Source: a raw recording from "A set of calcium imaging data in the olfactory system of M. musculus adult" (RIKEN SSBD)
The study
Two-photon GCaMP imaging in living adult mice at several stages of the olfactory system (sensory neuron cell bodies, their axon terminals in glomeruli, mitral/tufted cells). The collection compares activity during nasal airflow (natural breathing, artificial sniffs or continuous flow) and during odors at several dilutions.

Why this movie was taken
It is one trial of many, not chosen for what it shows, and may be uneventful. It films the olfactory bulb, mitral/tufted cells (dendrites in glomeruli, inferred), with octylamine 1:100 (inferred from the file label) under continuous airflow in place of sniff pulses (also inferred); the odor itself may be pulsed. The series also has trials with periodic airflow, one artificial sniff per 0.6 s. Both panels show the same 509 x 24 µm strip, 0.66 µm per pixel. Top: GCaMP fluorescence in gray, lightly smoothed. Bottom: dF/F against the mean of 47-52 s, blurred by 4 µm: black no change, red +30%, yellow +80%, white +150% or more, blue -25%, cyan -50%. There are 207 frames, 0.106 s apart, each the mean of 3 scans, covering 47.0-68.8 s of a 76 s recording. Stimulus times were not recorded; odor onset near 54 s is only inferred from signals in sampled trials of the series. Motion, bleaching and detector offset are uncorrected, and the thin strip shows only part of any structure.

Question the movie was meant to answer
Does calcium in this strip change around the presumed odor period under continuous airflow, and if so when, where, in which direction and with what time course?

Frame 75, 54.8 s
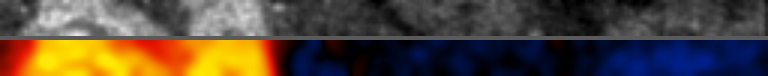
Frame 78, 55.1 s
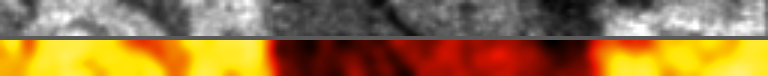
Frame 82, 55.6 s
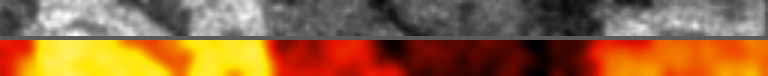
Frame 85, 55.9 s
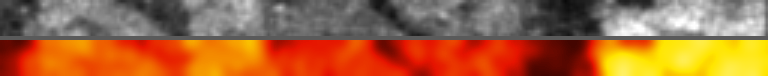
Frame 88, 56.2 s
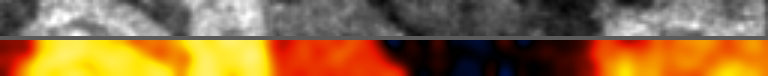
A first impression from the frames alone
Each odor-period pulse seems to actively shut off the central glomerulus; when the pulse is missed, its calcium stays up. Seen: during the bursts the central tuft falls from about +30-50% to near rest in about 0.2 s, around each surge of the leading pair. At the missed eleventh burst near 61.0 s it does not empty: about +63% at 60.8 s, +52% at 61.2 s and still about +40% at 63.9 s. Its first visible reaction to the odor was a dip to about -12% at 54.9-55.0 s. Established: GCaMP decay sets a lower limit on how fast signal can fall, and the fast falls show that limit is short here. Inference: spiking probably continues after the last pulse, so the earlier fast falls were probably imposed by the next pulse, for example through short-axon or periglomerular inhibition, rather than by passive loss of excitation. The native response may be 'inhibit, then fire late'. The notes treat the delay mainly as late sensory input, which does not by itself explain why the shutoff disappears when the pulse does. One caution: some falls begin slightly before the leaders surge, so the leaders' own output may not be the trigger.

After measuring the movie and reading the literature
Each odor pulse seems to interrupt one glomerulus
In two of two recordings from a mouse smelling ten quick puffs of octylamine in steady airflow, one spot in the smell centre of the brain fell after each of the first nine puffs but stayed active for seconds after the tenth, as if each new puff interrupts it; what does the interrupting was not tested.

What would settle this could not be done here: no pulse was omitted within a train, valve times are missing, and the sensory axons of this glomerulus were not filmed. The cause is therefore open. The pattern itself is clear, in one glomerulus and two continuous-flow trials.

In steady airflow, ten octylamine bursts reach the bulb about 0.6 s apart, and the leftmost tufts fire with each. The central tuft beyond the oblique gap peaks roughly 0.4 s after each leader rise and then falls from about +46 to +7% over a third of a second. It drops by 33-48 points after 18 of 18 pulses that another pulse followed, but by only 10 and 16 after the two final pulses. It then stays near +40% for seconds. Nothing was 'missed': all four trials end after ten bursts. Its first reaction is a dip deeper than any pre-odor window in both trials. Scan averaging, blur, saturation, sideways motion and spill-over do not explain this.

A tuft that can hold its calcium for seconds yet falls in every cycle but the last is most simply being interrupted by the next pulse. A pulse model limited to excitation fits the train worse in all in-sample and cross-trial comparisons, though the cross-trial margin is small, one post-train comparison goes the other way and the late decay is a tie. The earlier, simpler version favoured excitation only after the train in 2 of 6 fits.

Several results go against the first reader's mechanism. About a third of each fall is over 0.1 s before the imaged leaders' half-rise, and most by half-rise. The leaders may lag after the first burst, which would explain part of this, but that rests on an inferred clock. In periodic airflow the same tuft falls just as fast after the odor, with the leaders flat, so fall speed is no evidence for inhibition, and withdrawn excitation can do it. The dip cannot be seen in those two trials because ordinary airflow troughs are as deep. It was not general either: beyond pre-odor range in one other late tuft in one of two trials.

The suppression could arise in the nose, at axon terminals or in the bulb. The nearest paper opened, PMC8059884, found suppressed M/T calcium nearly always accompanied by reduced glutamate, which favours an early source. Late input that becomes sustained only after the last pulse remains a real rival, at about 30%.

Suppression, late phases and prolonged responses are individually known. What may be new is their combination at the end of a train. The likely source paper was unreadable, and its Fig. 8 or S8 may plot it.

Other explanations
1. Late rhythmic sensory input that lapses between pulses and becomes sustained only after the last one (about 30%). For: falls begin before leaders rise; equally fast falls with silent leaders in periodic flow; modelling margin small across trials. Against: below-rest dip in 2 of 2; it needs drive that persists only when no pulse follows.
2. Suppression in sensory neurons or terminals, inherited by M/T cells (a version of the best explanation). For: PMC8059884 finds M/T calcium suppression nearly always matched by reduced glutamate; leaders fall to about -30% after the train, so resting activity can be suppressed. Against: not measured here.
3. Short-axon or periglomerular inhibition driven by the imaged leaders. For: the dip starts with the leaders' first rise. Against: later falls lead the leaders' rises; unseen faster glomeruli would be needed.
4. Off-response or rebound after the train, with passive falls before it. For: R dips, then rises to a plateau. Against: C2 never dips before its plateau.
5. Motion, saturation, bleaching or neighbour spill-over (under 3%): checks.

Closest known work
Nearest: PMC8059884 (opened, passages read): glutamate and calcium imaging of M/T glomeruli. Same: slow facilitating and prolonged responses, suppression, diverse sniff-linked timing. Differs: suppression largely inherited from reduced glutamate. Left as possibly new: in one glomerulus under steady airflow, falls after every followed pulse and none after the last, not seen in the passages read.
PMC6597857 (opened, passages read): inhalation-linked M/T dynamics; feedforward juxtaglomerular inhibition proposed to diversify timing; suppression in 9% of mitral and 2% of superficial tufted pairs. Differs: inhalation-driven.
PMC9145232 (opened, passages read): odor pulses at 2-20 Hz with near-constant airflow; 16 of 34 responsive pairs hyperpolarised at 2 Hz; GABA-A clamp alters coupling. Differs: electrophysiology of cells; no end-of-train release in the passages read.
PMC6397952 (opened, passages read): M/T cells signalling concentration increments or decrements. Differs: sniff-to-sniff steps.
PMC7335155 (abstract opening in search only): antagonism in olfactory sensory neurons; relevant to rival 2.

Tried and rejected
- In-plane motion as cause of the dip: shift under 0.3 display px.
- Spill-over from the bright neighbour: C2 halves alike. Saturation: none in C2.
- Excitation-only pulse models: worse in the train in all comparisons, but not decisive afterwards.
- Leaders as necessary trigger: weakened by checks.
- Testing the dip in periodic flow: failed, hidden by airflow troughs.
- A general dip of all late tufts: not supported; beyond pre-odor range in R in 1 of 2 trials and C1 in 0 of 2.
- Sinusoid phase before odor: extrapolation error too large. R half-rise times: detector often failed.

